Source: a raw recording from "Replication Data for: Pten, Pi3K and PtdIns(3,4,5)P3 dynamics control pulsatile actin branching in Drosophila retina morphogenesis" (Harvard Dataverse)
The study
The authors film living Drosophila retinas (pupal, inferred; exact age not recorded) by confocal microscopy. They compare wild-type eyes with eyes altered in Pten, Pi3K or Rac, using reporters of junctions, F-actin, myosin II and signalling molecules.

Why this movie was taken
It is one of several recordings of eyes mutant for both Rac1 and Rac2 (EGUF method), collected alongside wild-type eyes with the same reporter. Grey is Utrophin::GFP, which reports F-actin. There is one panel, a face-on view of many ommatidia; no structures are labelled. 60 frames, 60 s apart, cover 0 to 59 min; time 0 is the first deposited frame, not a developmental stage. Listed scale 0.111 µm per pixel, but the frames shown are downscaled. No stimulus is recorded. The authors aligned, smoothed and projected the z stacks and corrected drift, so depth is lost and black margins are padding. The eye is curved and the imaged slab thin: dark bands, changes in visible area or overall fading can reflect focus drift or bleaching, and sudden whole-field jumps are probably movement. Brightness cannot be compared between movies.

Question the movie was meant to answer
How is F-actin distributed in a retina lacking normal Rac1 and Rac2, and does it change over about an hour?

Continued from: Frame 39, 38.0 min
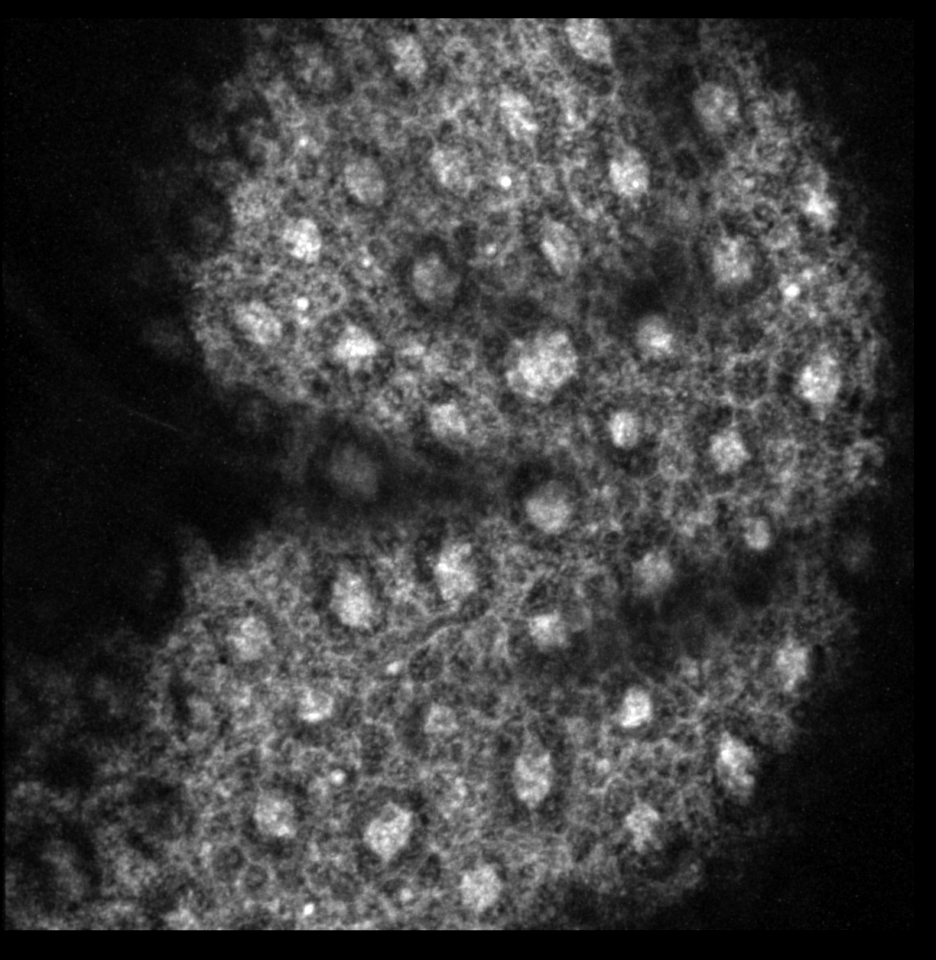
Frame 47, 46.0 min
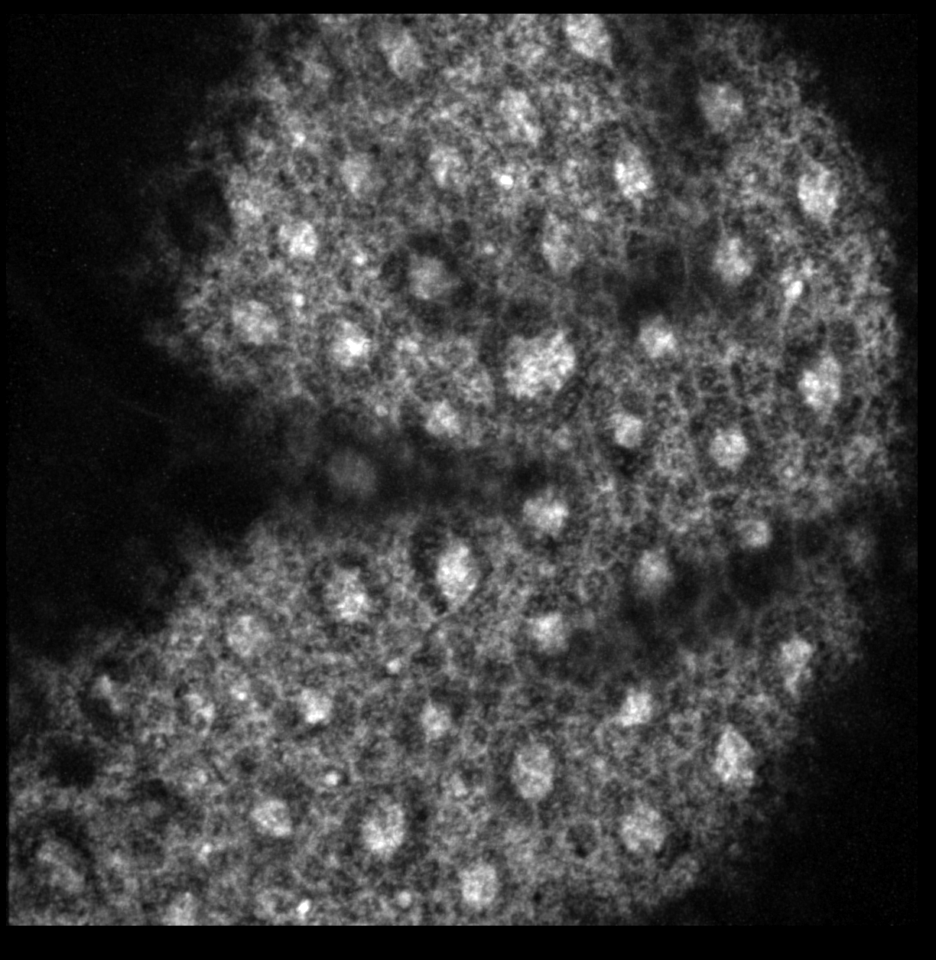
The ommatidial cores keep their F-actin over these eight minutes, and the marginal losses at 38 min partly reverse, again favouring a shift in imaged level over dismantling. One core near the outer margin goes from an irregular fragment to a full oval by about 41 to 43 min as more surrounding tissue becomes visible; a core in the lower half also fills out, and meshwork covers much of a former dark hollow near the opposite edge. Others at the receding edge stay dim, so the slab has not returned to its earlier level there. The oversized core stays lobed and does not split.

The cleft between central cores fades by about 43 min, leaving a short dark gap beside one core's halo at 46 min. My surface groove was therefore either shallow and transient or simply moved out of the slab.

Near the outer margin, a compact actin-rich focus that has kept its place since the start elongates from 45 min and trails a thin strand by 46 min. Similar foci sit between ommatidia in the wild-type eyes, at alternate corners of the lattice, where bristles form, so this is probably a bristle-group apex; the strand may be an adjoining contact. Nearby small polygons persist while their interiors flicker, without forming a regular lattice.

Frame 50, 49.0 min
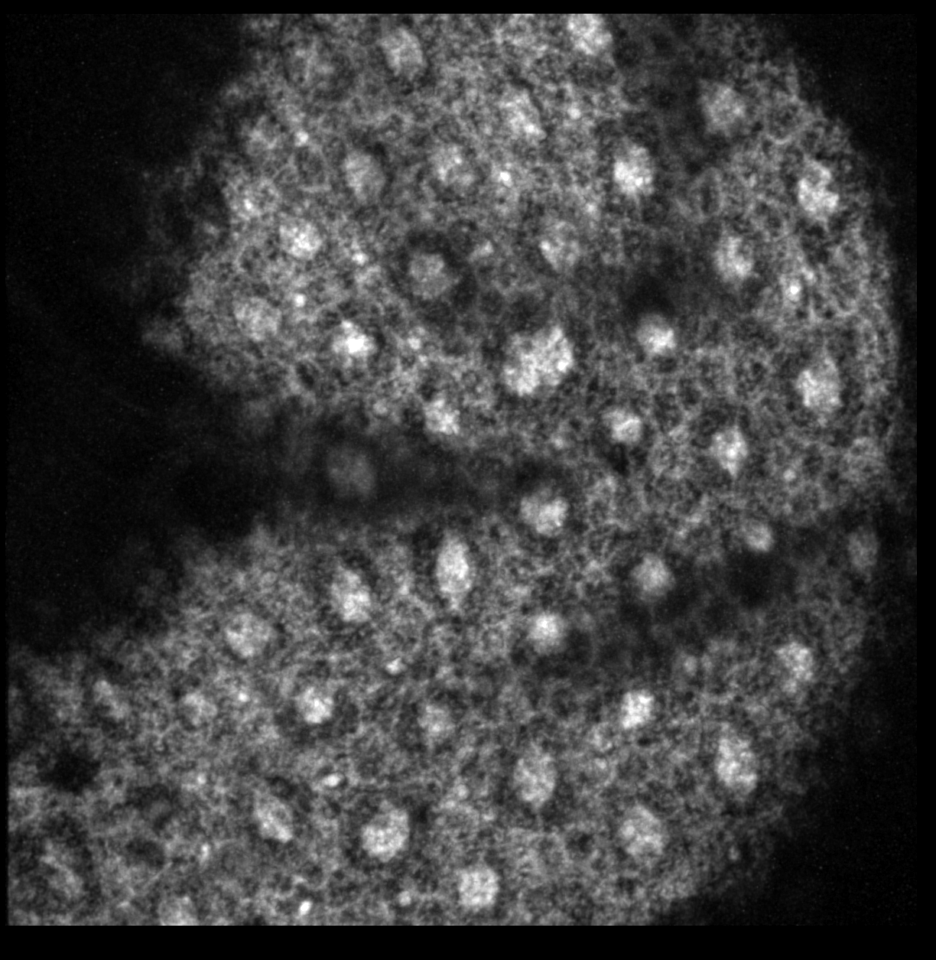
The ommatidial cores keep their F-actin and positions while the finer actin around them keeps remodelling. The oversized core stays about twice the area of the larger ordinary cores and keeps the notch between its lobes, which has come and gone since at least 13 min. It could be two ommatidial cores lying together, perhaps never properly separated during patterning, but without cell markers this is a guess, and a notch is not a split.

The focus near the outer margin loses its elongated shape and trailing strand by 48 to 49 min, leaving the small round form it has had for most of the movie. Its fixed place between cores keeps a bristle-group apex the likeliest identity; only the brief tail needs another cause, such as a neighbouring contact leaving the slab. A thin strand below one oval core in the lower half persists throughout, as expected of a stable contact between two primary pigment cells.

Cores along both margins become clearer, probably as the slab reaches them, and the dark gap beside one central halo fills. Between cores the meshwork still reshuffles without forming a regular lattice.

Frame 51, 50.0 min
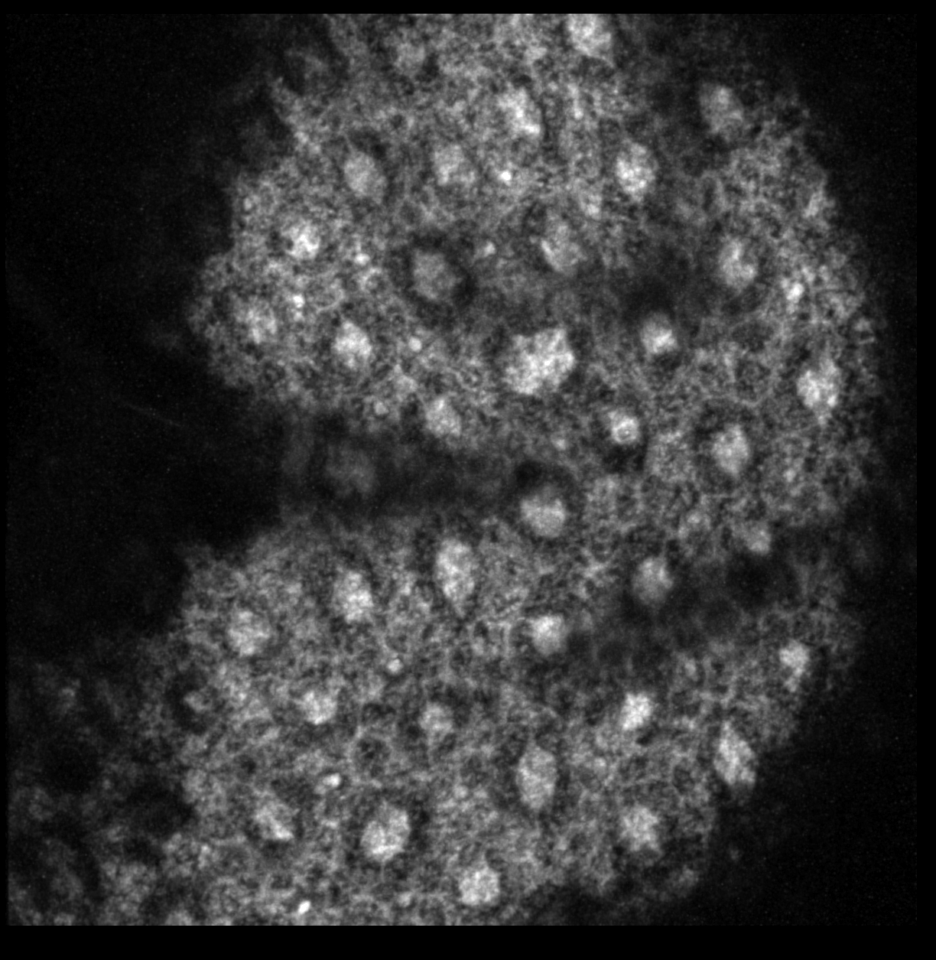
The ommatidia probably keep their actin organisation in this minute, while the imaged level steps back toward the apical surface. The visible retina shrinks from several sides, by about 15%, and a group of cores along one margin fades with the meshwork around them, yet the central cores hold their positions and F-actin. This repeats the abrupt changes at 14, 24 and 38 min, with slower recovery in between. That rhythm suggests gradual drift deeper followed by refocusing or a tissue shift, rather than cycles of actin disassembly.

At the new edge, one core shrinks to a small remnant inside a dark hollow, and halos around two central cores darken. Both fit core and primary-cell surfaces lying below the neighbouring cells' apical actin. One rounded, actin-poor cell profile also stands out in the lower half, but its identity is unknown.

The oversized core keeps its lobed outline and notch through the step, with slightly lower contrast, so there is neither progressive separation nor closure of its two parts.

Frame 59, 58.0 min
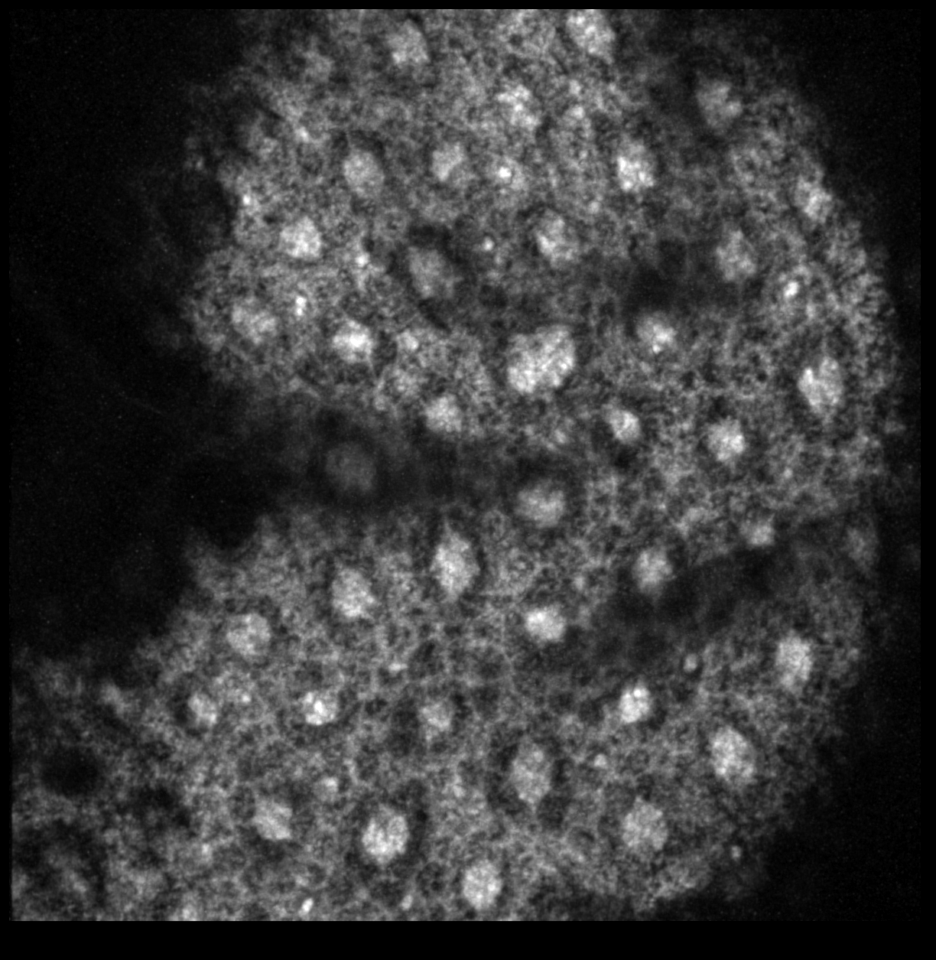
The ommatidial cores keep their F-actin and places through another gradual, incomplete recovery of the imaged margins, supporting drift deeper after the abrupt step at 50 min. The core remnant in a dark hollow becomes a compact cluster again by 58 min, and an irregular core near the outer margin fills to an oval. Small polygons also sharpen between cores in the lower half, as expected nearer the contacts.

Faint cell outlines cross the persistent dark band, so epithelium continues through it, probably as a fold lying below the slab. Two small actin-rich foci become distinct nearby; they could be bristle-lineage apices, but no marker shows this.

The tail below one oval core is clear at 53 min and faint by 58 min, but it keeps the same place across the low-actin ring. A standing contact between two primaries, dipping in and out of view, fits better than a retracting protrusion. Across nearly an hour, the oversized core never splits and no regular lattice emerges, although the meshwork keeps remodelling. Wild-type eyes of this dataset have evenly spaced cores and a clearer lattice, but their age is not matched, so part of the difference could be stage.

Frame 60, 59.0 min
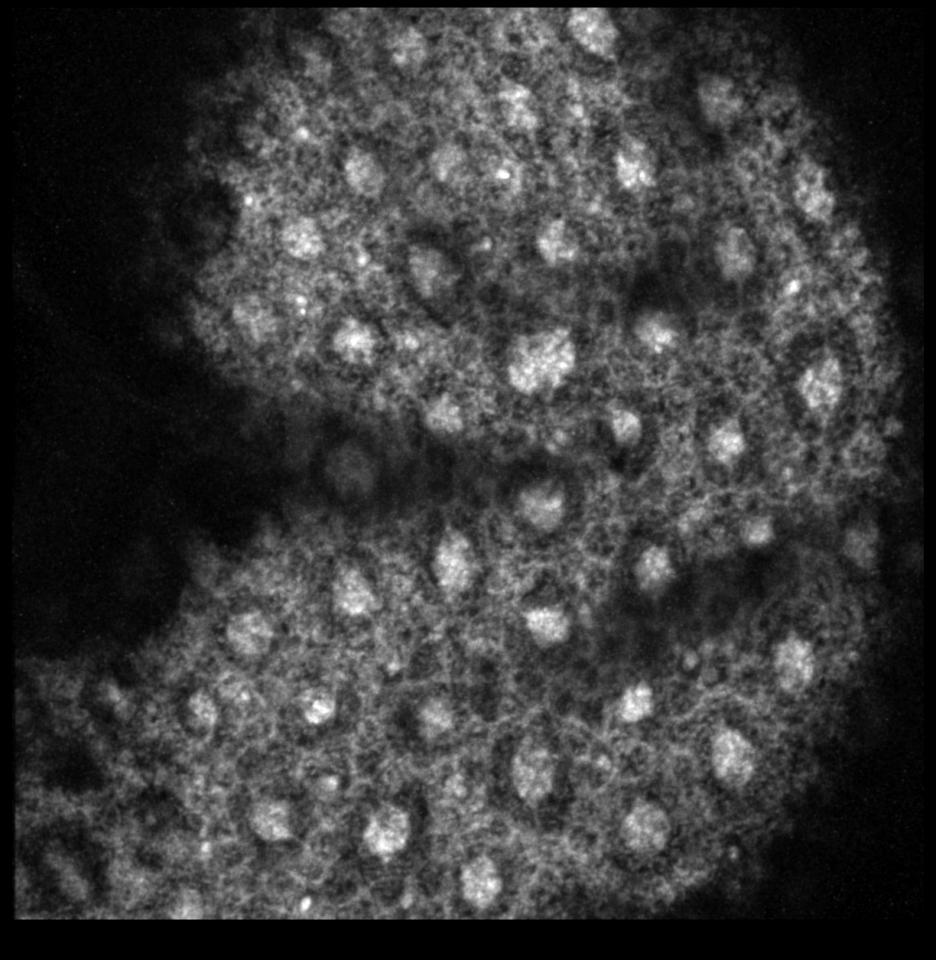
The surrounding cells' contacts come more clearly into view in the lower half, while the ommatidial cores keep their F-actin and positions. Around one oval core, thin curved F-actin lines become distinct beyond its low-actin ring, and one arcs past a small bright focus nearby. These lines are longer and smoother than the flickering meshwork, so they are probably contacts between neighbouring cells or the outer edge of the primary pigment cells. Their appearance together within a minute fits the slab reaching the contacts better than new cable assembly, though rapid actin recruitment cannot be excluded.

A fine tail is faintly visible below this core, in the place it has held in earlier frames, as expected of the contact between its two primaries. A dark, actin-poor profile also sharpens beside another core; its identity is unknown.

The hour ends with stable, uneven cores, including the unsplit oversized one, wrapped by probable primary cells and set among several-abreast cells whose fine actin still remodels, with no resolved hexagonal lattice.

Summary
This retina, largely mutant for Rac1 and Rac2, keeps F-actin arrangements with different dynamics. Dense F-actin cores, probably the cone cell and photoreceptor apices of ommatidia, hold their positions and approximate sizes from 0 to 59 min. Low-actin rings around at least half of them, bounded by a thin outer line and crossed by straight strands at the tips of the core, are probably paired primary pigment cells; they are present from the start and match the wild-type eyes of this dataset. Outside them, a fine apical grain reshuffles each minute over cell outlines that stay in place, so actin still turns over, perhaps through residual Rac, Mtl, formins or other Arp2/3 activators. Small bright foci that persist all hour between cores are probably bristle-group apices.

Polygonal contacts show best at 10 to 13 and 22 to 23 min, and in patches at 34 to 37 and 58 to 59 min. Whole groups of cells change together, so the slab probably reached contacts that already existed. Abrupt shrinkage of the visible retina at 14, 24, 38 and 50 min is followed by slow recovery, only partial after 38 and 50 min, again favouring shifts in imaged level over actin disassembly. No regular hexagonal lattice forms.

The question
The movie answers partly. F-actin concentrates in discrete, uneven cores, with low-actin primary-like rings around many, and a mottled apical meshwork with thin contacts between them (0, 21 and 37 min). Over the hour this large-scale pattern persists, while the fine actin remodels throughout. I see no convincing lasting redistribution, because the larger changes (13 to 14, 24, 38 and 50 min) look like shifts in imaged level. The slow fall in signal cannot be told from bleaching and focus drift. Wild-type eyes with the same reporter have the same cores, rings and foci, but evenly spaced, with fewer cells between ommatidia. Two other Rac1 Rac2 eyes also have several small cells between cores, which suggests a shared mutant feature, yet they are more regularly spaced. Ages are unrecorded, so lattice differences cannot be assigned to Rac loss alone.

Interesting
First, one core is about twice the area of the larger ordinary cores and lobed, with a notch that comes and goes from at least 13 min, yet it never splits. It could be two ommatidia left unseparated, or one with extra cells. I saw no comparable core in the two wild-type or two other mutant eyes. I am confident of its size but not its origin; junction and cone cell markers would allow its cells to be counted.

Second, core and primary-cell surfaces may lie below the surrounding apical actin, since dark hollows replace marginal cores when the slab shifts (24, 38 and 50 min). A wild-type eye also shows dim cores among brighter lattice cells, so this may be normal relief on a curved eye, not a Rac effect. Confidence is moderate; unprojected stacks with a membrane marker would test it.

Third, primaries appear to have wrapped the cores while several cells still lie abreast between them (13, 23 and 59 min). In wild type, wrapping is complete by about 20 h after puparium formation and the one-cell-wide lattice follows [PMC3886913]. Either this eye is at that intermediate stage, or lattice cells fail to intercalate or be removed. The arrangement is fairly clear, its cause uncertain; staged wild-type and mutant eyes with a junction marker, filmed for longer, would distinguish delay from failure.

